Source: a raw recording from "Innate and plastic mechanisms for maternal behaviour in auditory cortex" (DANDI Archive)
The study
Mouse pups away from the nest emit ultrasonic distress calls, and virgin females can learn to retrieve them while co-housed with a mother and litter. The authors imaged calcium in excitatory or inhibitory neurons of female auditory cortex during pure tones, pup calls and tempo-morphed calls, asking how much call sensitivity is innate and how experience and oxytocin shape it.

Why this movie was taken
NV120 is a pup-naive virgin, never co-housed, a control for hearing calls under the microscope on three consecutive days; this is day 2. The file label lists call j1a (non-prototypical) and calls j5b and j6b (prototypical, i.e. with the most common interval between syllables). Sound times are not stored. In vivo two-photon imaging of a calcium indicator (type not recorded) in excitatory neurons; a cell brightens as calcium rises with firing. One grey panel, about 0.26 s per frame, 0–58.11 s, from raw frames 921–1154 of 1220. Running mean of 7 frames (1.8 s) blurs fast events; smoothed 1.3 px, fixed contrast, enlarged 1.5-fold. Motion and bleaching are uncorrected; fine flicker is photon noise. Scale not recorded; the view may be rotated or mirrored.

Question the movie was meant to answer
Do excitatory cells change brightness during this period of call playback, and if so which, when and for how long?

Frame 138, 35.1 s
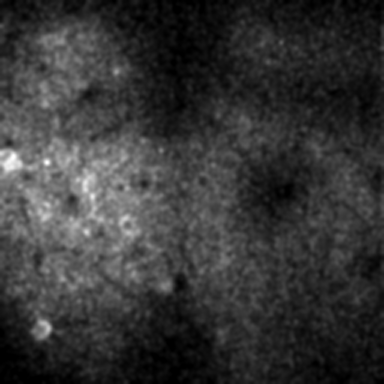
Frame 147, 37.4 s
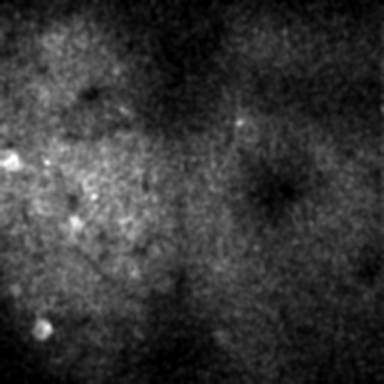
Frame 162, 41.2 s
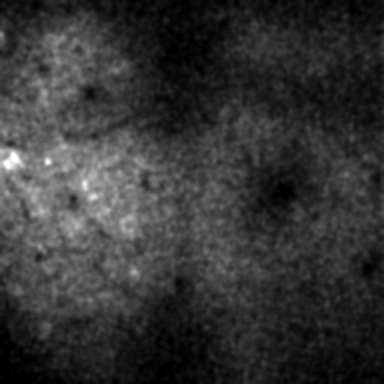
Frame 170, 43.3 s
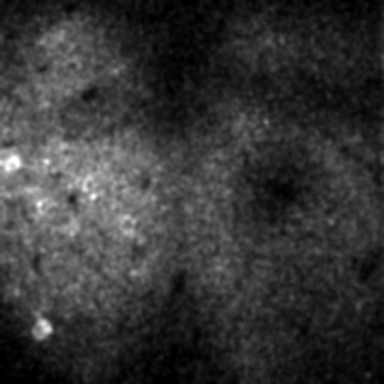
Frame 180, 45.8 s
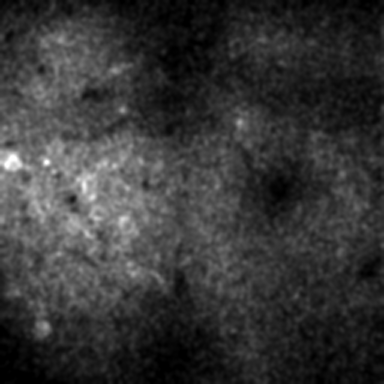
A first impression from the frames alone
One neuron escalates from near-invisible to bursts and then a plateau of about 8 s. Seen: the soma is a faint ring near 3-5 s and about 8-9 s and is absent at 31.5-33.0 s. It then peaks near 36, 43.7 and 49.2 s and again at 53-55 s. Peaks come closer together, and each fall is less complete: nearly lost at 41.2 s, a dim disc at 45.8-46.3 s, only a shallow dip near 51 s. Known: repeated spiking faster than clearance sums somatic calcium. Inference: rising excitability, loss of local inhibition, changing stimuli or arousal, or failing calcium control in an unhealthy cell. Sparse firing alone does not predict progressive build-up in one cell among quiet neighbours. The episodes are well above noise; the cause is open, and part of the later shape may be axial motion.

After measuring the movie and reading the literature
A mostly silent neuron fires in clustered bouts
In the auditory cortex of a mouse during a recording with pup calls, one nearly invisible neuron flares several times and then stays bright for more than ten seconds; other cells show similar runs, and the same cell does so in another recording and goes dark again, so this looks like ordinary clustered activity and not a special escalation or a sick cell.

The cause of this event cannot be tested here: the files hold no sound, behaviour or spike times. What can be tested is whether the brightening is real and whether it truly escalates.

It is real. One dim soma flares four times, at 36.4, 43.5, 49.2 and 54.8 s, and stays above half-maximum for over 10 s until the clip ends. All three troughs rise. But peak two is smaller than peak one, only 1 of 2 interval steps shortens, and the final peaks are nearly equal. Randomly placed bursts with a fixed decay give three rising troughs in 16-19% of simulations, so the order does not require growing excitability. The cell is also not alone: eight clear sites occur in this movie, including it.

The most useful comparison is the same neuron in other recordings. In 1 of 2 it makes three steps to a brighter plateau, then falls with a time constant near 1.0-1.25 s to near-invisibility. In the other it gives weak, separate events. Across six movies, 13 of 75 clear sites meet the same build-up criterion and 11 of 75 stay bright over 4 s, this cell counting in two movies. A stricter, flawed count gave 4 and 3 of 43 but missed this very cell.

I therefore favour clustered firing with summing calcium. Against this, the apparent decay lengthens within the clip, from 1.4 to above 2 s. I infer continued firing, yet indicator or calcium-handling changes are not directly excluded; full recovery in 741 makes lasting failure unlikely if file numbers follow recording order. The co-activity with other sites is suggestive in this movie (0 of about 99 shifts) but does not survive correction across six tests.

Could processing have produced it? The 7-frame mean blurs single bursts and can merge neighbours into one rounded event, so the number of bursts inside the plateau is unknown; it cannot make a 10 s bright epoch from brief noise. Display clipping flattens the tops, but unclipped pixels keep the dip. One optical plane leaves small axial motion possible: sharpness correlates at r 0.55, though static structures vary only 2-6%. The excerpt, 234 of 1220 raw frames, could make an ordinary bout look like a one-way progression, and it cuts off the end.

The nearest paper I opened, PMC4492006, reports irregular pyramidal firing separated by long quiet periods. What remains new is one more example in one pup-naive mouse. I claim nothing about naive animals in general, or about calls.

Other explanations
1. Rising excitability or local disinhibition: for, three of three troughs rise and apparent decay lengthens; against, amplitudes and intervals do not progress, and 16-19% of random surrogates do as well. One run cannot exclude it; about 10%. 
2. Call sequence, arousal or network state as the trigger: a cause within the best explanation, not an opponent. Untested because sound and behaviour times are missing; no probability is justified. 
3. Failing calcium handling or indicator toxicity: for, lengthening decay here and a bright soma; against, full recovery in 741, low baseline, dark centre in dim events. Recording order is inferred from file numbers, and day 3 was not available. About 4%. 
4. Axial motion at the tissue margin: for, sharpness r 0.55 and a dim location; against, static structures vary 2-6% with no matching 12-fold change. About 2% as main cause; it may alter the shape. 
5. Processing (running mean, clipping, clip end): about 2% as main cause; see full report.

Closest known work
Nearest: PMC4492006 (passages read): two-photon imaging of superficial pyramidal neurons in rat; irregular spiking with relatively long quiescence, firing in groups, temporal correlation up to 10 s in one supporting dataset. Same: clustered activity between silences. Differs: rat, resting activity, no calls. Left as new: only another example, in mouse auditory cortex. 
PMC2214813 (passages read): awake rat auditory cortex; under 5% of neurons highly active at any instant, heterogeneous responses. Differs: cell-attached, no minute-scale bouts. 
PMC7459331 (passages read): sound-locked bursting cells, 4.7% trained against 0.2% naive (Cal-520). Differs: learned, reliable, 150 ms window; locking is untested here. 
PMC11452489 (passages read): spikes on plateau depolarisations give large calcium signals; cultures, shorter. 
PMC9699699 (passages read): ultralong calcium signals in damaged GCaMP neurons in culture; here the cell recovers. 
PMC5830453 and PMC8387235, passages read: pup-call coding and maternal plasticity; no matching build-up in the passages.

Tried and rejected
Motion and saturation as main drivers. Call timing from neuropil periodicity: weak, inconsistent periods in the three NV120 clips, so no sound times inferred. A first automatic count was rejected because its own positive control failed: the noise estimate was inflated by this cell's long activity. It gave long events in 3 of 43 clear sites and build-up in 4 of 43. The corrected count with field-wide noise finds this cell and gives 11 of 75 and 13 of 75; counts depend on thresholds. A first surrogate retained only 118 of 20,000 runs, 22.9% rising; the corrected one gave 16-19% of 946-8,079 runs. My first report cited NV103 and NV108 long epochs without denominators; these are now given.

